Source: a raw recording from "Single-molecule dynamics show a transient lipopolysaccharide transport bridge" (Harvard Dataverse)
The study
The authors label one Lpt subunit (LptA, B, C, D or E) at a time in bacteria, inferred to be live Escherichia coli, and film it by TIRF microscopy, which lights only the side of each cell next to the coverslip. By general knowledge, these proteins carry LPS from the inner to the outer membrane. Fast movies serve tracking; slower ones, like this, serve spot lifetimes.

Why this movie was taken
It is one of several recordings of cells treated with an LPS-synthesis (LpxC) inhibitor, to compare with untreated controls. Treatment and subunit are inferred from file names; compound, dose and duration are unknown. Grey is labelled LptB, the cytoplasmic ATPase of the inner-membrane complex; tag and dye are unknown. Single panel, 150 frames, 0.50 s apart (0 to 74.8 s), the start of a 200 s recording; nothing is added during it. The field is a spot-rich 30.7 µm crop, 0.080 µm per pixel, smoothed and background-subtracted, with fixed contrast and no bleach or drift correction. Cell outlines are not shown. Brightness and spot counts cannot be compared between movies. Spots can vanish by bleaching, blinking or leaving the lit zone; some may be dye on the glass.

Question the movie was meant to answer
With LPS synthesis inhibited, how long do LptB spots persist, and do they stay in place or move?

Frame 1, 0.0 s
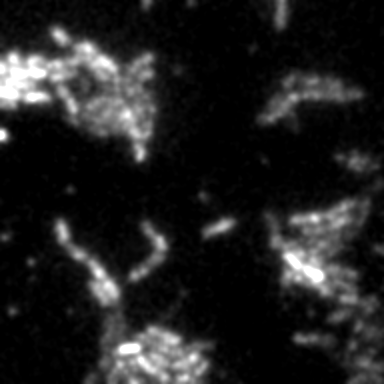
These rod-shaped bacteria, inferred to be E. coli, build LPS at the inner membrane and must move it to the outer leaflet of the outer membrane. In the known machine, an LptB dimer in the cytoplasm hydrolyses ATP beneath LptF and LptG, driving LPS onto LptC and along a periplasmic LptA bridge to LptD–LptE in the outer membrane. A bridge spanning both membranes should tether LptB, because outer-membrane proteins barely diffuse; an inner-membrane complex without a bridge should wander more freely. LpxC catalyses the first committed step of lipid A synthesis, so inhibiting it should starve the machine of cargo. The experiment asks whether LptB then still holds its position, and for how long.

At the start, labelled LptB is so abundant that its signals merge and fill the cell bodies: a lone rod about 2.5–3 µm long, bent end-to-end chains and packed clusters all glow along their length. This fits many complexes spread over the membrane, though free cytoplasmic LptB would add to it. A few cells far outshine their neighbours, probably through differing LptB level, labelling or contact with the glass. Faint isolated dots between cells may be stuck dye. One frame cannot separate tethered from mobile molecules; that needs the signal to thin.

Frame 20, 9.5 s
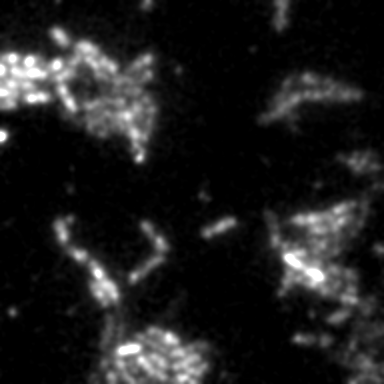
The labelled LptB pool is thinning slowly, most likely because the dye bleaches: cells whose signal stays within the display range lose about 7% by 9.5 s while holding their places. Loss of LptB from the membrane could look similar, but nothing here requires it. The remaining LptB stays almost as evenly spread along most cells as at the start.

Separate LptB foci stand out in the brightest cluster, partly because its signal drops back below the display limit. One near its upper edge holds roughly the same place from the first seconds, as a tethered complex would, although several overlapping molecules could produce the same spot and clipping hides its fluctuations. Another, at the cluster's inner margin, sharpens from about 6.5 s and remains at 9.5 s. Bleaching alone cannot brighten a site, so LptB may have arrived or paused there, or a dye may have recovered from a dark state. At the lower tip of the adjoining cells, LptB is already concentrated at 0 s, brightens near 4 s and then dims without vanishing. In the dimmer neighbouring cells the fine pattern keeps reshuffling, compatible with mobile LptB or blinking. The signal is still too crowded to follow single molecules.

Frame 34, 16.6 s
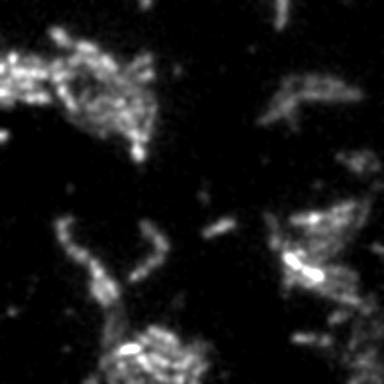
LptB is separating into longer- and shorter-lived foci while the labelled pool keeps dimming. In the brightest cluster, the upper-edge focus still holds its place at 16.6 s, consistent with LptB held in a bridge, or with an aggregate or several overlapping molecules. A second focus beside it is lost by about 14–15 s. The inner-margin focus weakens within about 1.5 s of 9.5 s, flickers, then merges into the glow, so if LptB paused there it did so for only seconds. A focus on the cluster's lower edge, bright since the start, falls by at least a quarter within 1 s, between 15.1 and 16.1 s. So abrupt a loss suits a few LptB dyes bleaching or blinking, or LptB leaving, better than gradual bleaching of many. Brief whole-field softening, strongest near 13 s, makes single-frame dips unreliable.

At the lower tip of the adjoining cells, the LptB patch recovers from about 11 s to the brightness it had near 4 s. At 16.1 s its brightest point jumps about 0.5 µm inward in a single 0.5 s step, broadening the patch. The patch was already double at the start, so a second LptB site lighting up beside the first explains the jump better than transport. Elsewhere the rods and chains stay put while their fine texture reshuffles, so mobile LptB remains plausible but untracked.

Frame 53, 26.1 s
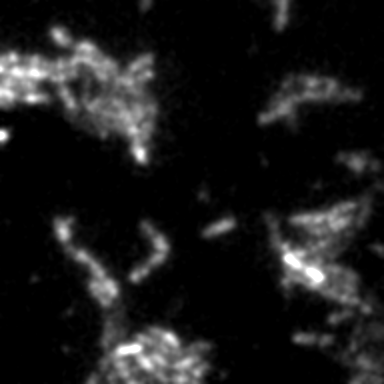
LptB foci are dimming and lighting up at fixed sites while the cells stay put. In the brightest cluster, the upper-edge focus is bright until about 20–21 s and dims by at least a quarter by 23 s, yet a weaker spot remains at the same place. Some LptB is therefore still confined there after more than 20 s; the partial loss suits a few dyes among several bleaching, blinking or leaving. A focus in the upper rod of the right-hand group, bright from about 14 s, is gone by about 18 s.

On the cluster's lower edge, the focus that dropped near 16 s lights up again within one 0.5 s step at 25.6 s. A return this abrupt cannot come from bleaching; one or a few LptB molecules may have bound there, or a dye may have left a dark state.

At the lower tip of the adjoining cells, the LptB patch persists, stays at the tip and becomes brightest near 26 s; its earlier inward jump does not develop into travel. The upper bend of the long chain brightens from about 23 s, so LptB may be arriving there, or that bend may be settling closer to the glass. Elsewhere the fine pattern still reshuffles, leaving a mobile LptB fraction plausible but unproven.

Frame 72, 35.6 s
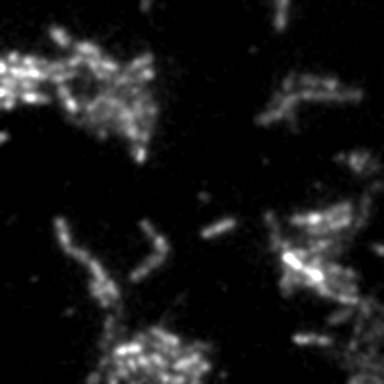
LptB patches are still staying in place for seconds to tens of seconds while their signal turns over. On the brightest cluster's lower edge, the focus that relit at 25.6 s stays bright at one place to 35.6 s, with only small flicker. LptB at that site is confined for at least 10 s. The lower-tip patch also keeps its position, weakening most clearly after about 31 s. Its gradual loss fits several LptB dyes bleaching better than one complex leaving, though LptB exchange or a slight lift off the glass is possible. The extra signal near the upper end of the long chain fades by about 28.6 s and returns only weakly near 34–35 s, so it does not show lasting accumulation.

In the rod bordering the gap within the large cluster, a patch strengthens near the lower end by about 29 s and remains there through 35.6 s, despite flicker. The same end was briefly bright near 3–4 s and 15 s, so LptB may be held there repeatedly, or dyes may be recovering. A similar patch in the upper rod of the right-hand group stands out only at the end, too late to judge.

Optical blur makes even an isolated dot look about 0.6 µm across, most of a cell's width, so patch size cannot tell one LptB from several. Molecules could exchange within a steady patch.

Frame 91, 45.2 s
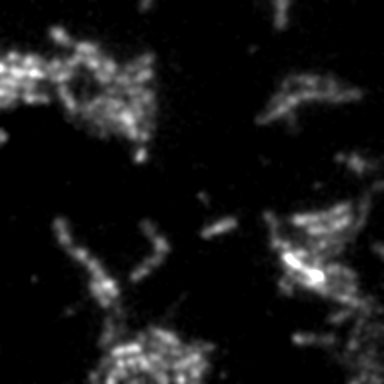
LptB foci are still forming and dissolving while the cells hold their places, so the turnover is in the labelled molecules rather than the cells. On the brightest cluster's lower edge, the focus that lit at 25.6 s drops within one 0.5 s step at 37.1 s, after about 11.5 s. The lost signal has the size of a single blur-limited spot and is about as bright as isolated dots between the cells. One LptB dye, or a few, bleaching, blinking or leaving would explain it.

In the rod bordering the gap, the lower patch holds its position through about 38.7 s, weakens from 40 s and is nearly level with the rest of the rod by 45.2 s, a stay of roughly 10–15 s. The patch in the upper right-hand rod dips at 37.1 s but returns at the same place within 0.5–1 s and stays until about 40.7 s, so LptB was probably held there for some 6 s with one blink.

The lower-tip patch remains fixed, as it has since the start, and stands apart as LptB signal beside it fades, though it is itself dimmer. That suits tethered complexes, but an aggregate or LptB confined at a cell pole would look alike. About 3 µm inward from it, another patch builds from about 40 s, peaks near 43.7 s and persists, so LptB may be arriving or dyes recovering. No patch can be followed travelling between sites.

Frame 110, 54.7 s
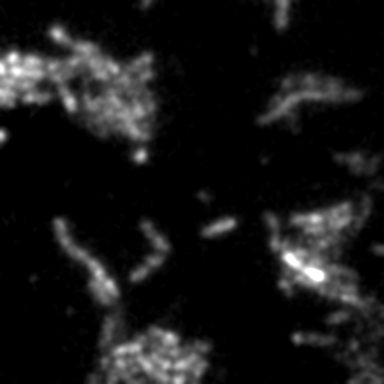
LptB signal is returning to sites it had partly left, while other LptB patches dissolve. On the brightest cluster's upper edge, the focus that had dimmed brightens sharply at 48.2 s, falls back, then stays bright from about 51 s to 54.7 s at its old position to within about 0.1 µm. In the rod bordering the gap, the lower patch was level with the rest of the rod until about 46.7 s, strengthens again by 48.2 s and, despite a dip near 50 s, stands out at the same end at 54.7 s. Permanent bleaching cannot explain a return. LptB may be recaptured there, dyes may be recovering, or those cell ends may sit closer to the glass. The earlier 10–15 s estimate for the gap-rod patch was therefore a visible episode, not necessarily one LptB stay.

About 3 µm inward from the lower tip, the patch that built from 40 s persists to about 48 s, then spreads into the surrounding glow by 54.7 s, suiting LptB dispersal or bleaching. The tip patch itself reaches its dimmest near 49–50 s without disappearing and begins to recover. LptB confinement thus still varies between sites, but without untreated cells none of this can be tied to LPS inhibition.

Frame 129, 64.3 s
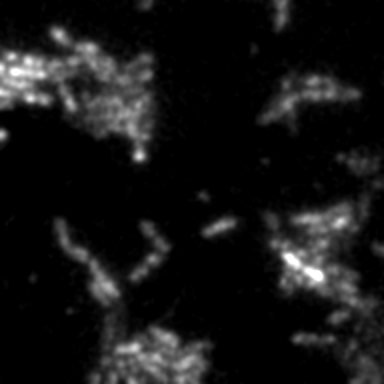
LptB still combines one long-lived site with others that turn over within seconds, and the cells themselves do not move. The lower-tip patch, visible since the start, keeps its place through 64.3 s. Its signal is not constant: from its dimmest near 50 s it recovers by roughly half by 58 s. Bleaching cannot do that, so labelled LptB is being added or exchanged there, dyes are recovering, or the tip has settled closer to the glass. LptB is confined at this site, but the patch could be many tethered complexes, a polar pool exchanging molecules, or an aggregate.

Along the brightest cluster's lower edge, LptB signal switches on within one 0.5 s step at 55.7 s, within about 0.3 µm of where it switched off at 37.1 s and by a similar amount. It stays on, peaking at 62.8 s. Repeated steps of similar size at one site suit one LptB dye blinking, or single complexes rebinding.

In the rod bordering the gap, the returned patch stays strong to about 57.7 s, then weakens until signal is more even along the rod. This episode, roughly 10 s, suggests repeated occupancy or dye blinking at one cell end. Two to three micrometres inward from the tip, an elongated LptB signal is clear at 59.2 s, reduced to a focus by 61.2 s and faint by 62.8 s, probably a brief coincidence of molecules rather than transport.

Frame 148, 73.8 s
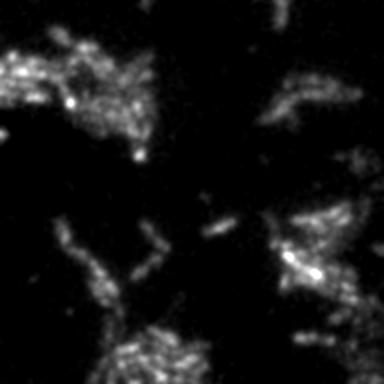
LptB is again concentrating and dispersing at fixed sites within seconds, while the cells hold still. On the brightest cluster's lower edge, the focus steps up at 65.3 s, dominates to 69.3 s, then drops within one 0.5 s step at 69.8 s to a weaker, elongated patch that remains brighter than before 55.7 s. So rapid a change suits one or a few dyes bleaching or blinking, or LptB leaving a site where other LptB stays, better than gradual bleaching of a large aggregate.

In the rod bordering the gap, LptB signal is weak at 65.8–67.3 s, gathers toward the lower end by 72.3 s and is a bright, compact focus by 73.8 s. This third episode there since about 28 s makes a favoured site more likely, but repeated blinking or closer contact with the glass remains possible.

The lower-tip patch persists, as it has throughout the recording, so LptB can remain locally confined for more than 70 s under presumed inhibition. Whether individual complexes stay that long, and whether inhibition changes it, cannot be settled without single-molecule tracks and untreated cells.

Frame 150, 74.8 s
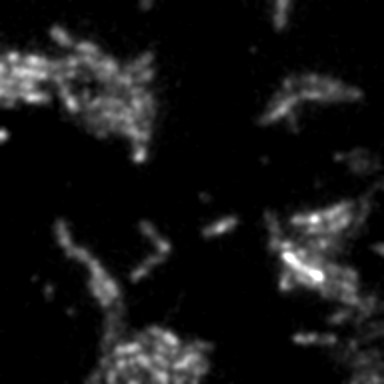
LptB loses its compact focus in the rod bordering the gap almost at once: it is bright at 73.8 and 74.3 s, then at 74.8 s only a weaker, elongated signal remains at the same cell end. The cell stays put, so a drop within one 0.5 s step probably reflects one or a few dyes blinking or bleaching, or LptB leaving, rather than a large tethered group dispersing. The third episode's bright phase was therefore brief; dim signal persists there, so a favoured site remains possible but is not strengthened.

In the upper rod of the right-hand group, a focus sharpens by 74.8 s where there was only a hint at 74.3 s. LptB may have paused there, or a dye recovered; with the sequence ending here, its stay cannot be judged.

The lower-tip patch dims slightly but holds its place. Local LptB confinement thus coexists with rapid signal turnover under presumed inhibition, while single-LptB lifetimes and mobility remain unmeasured.

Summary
In the known machine, LptB hydrolyses ATP beneath LptF and LptG, driving LPS onto LptC and an LptA bridge to the outer membrane. A bridge should tether LptB; without one, LptB should diffuse more freely. Here, under presumed LpxC inhibition, labelled LptB filled the cell bodies at 0 s and still did at 74.8 s, after a loss of roughly 30% that was probably bleaching; the cells held still. Against this glow, LptB brightened and dimmed at fixed sites. A patch at the lower tip of the adjoining cells was present throughout, dimmest near 50 s and partly recovered by 58 s. The upper-edge focus in the brightest cluster dimmed at 21–23 s, stayed faintly visible and brightened again at 48 s and from 51 s. The lower-edge focus dropped at 16 s, lit at 25.6 s, dropped at 37.1 s and lit again at 55.7 s, mostly in single 0.5 s steps. In the rod bordering the gap, LptB rose and fell at one end, including about 29–40 s, 48–58 s and 72–74 s. Labelled molecules therefore exchanged, blinked, bleached or left the lit zone. No LptB was seen travelling between sites.

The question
Partly. Some LptB-rich sites persist in place under presumed inhibition: for the whole 74.8 s at the lower tip, and for seconds to over ten seconds elsewhere. Most are lifetimes of crowded patches, not of single LptB molecules: bleaching shortens apparent stays, while exchange or overlap lengthens them. The best single-molecule candidate is the lower-edge focus, whose on and off steps at 25.6 and 37.1 s bound a stay of about 11.5 s. Two untreated recordings from this dataset look different: their LptB forms discrete foci that rearrange, whereas in this and three other treated recordings it is smoother along the cells. That fits LptB being less often held in bridges, and in other work LpxC inhibition leads to loss of LptA and LptD, so the bridge is thought to come apart (PMC8727689). Differences in labelling level could also cause it, and a crude comparison of how long foci stay showed no clear difference. The movie gives no lifetime distribution or mobile fraction.

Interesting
First, LptB signal returns to the same sites. The lower-edge focus switches off and on by similar amounts within about 0.3 µm, and the upper rod of the right-hand group has a focus at 16.6 s, 35–41 s and 74.8 s. This could be a reusable bridge site or a blinking dye. The return is clear; the cause is not. Sparse labelling with two-colour LptB and LptD imaging, with fixed cells as a blinking control, would test it.

Second, the tip patch outlasts its surroundings and regains signal after 50 s. It could be a polar pool, clustered bridges or an aggregate. Its persistence is clear, its nature unknown. Bleaching only the patch and watching recovery, alongside an aggregation marker, would separate these.

Third, cells fade unequally: a bright rod in the lower cluster loses much of its excess by 45.2 s, while the brightest right-hand pair stays near the display limit. LptB content or physiological state may differ, though display clipping and glass contact make this weak. Unclipped intensities, a membrane dye and a viability dye would test it.

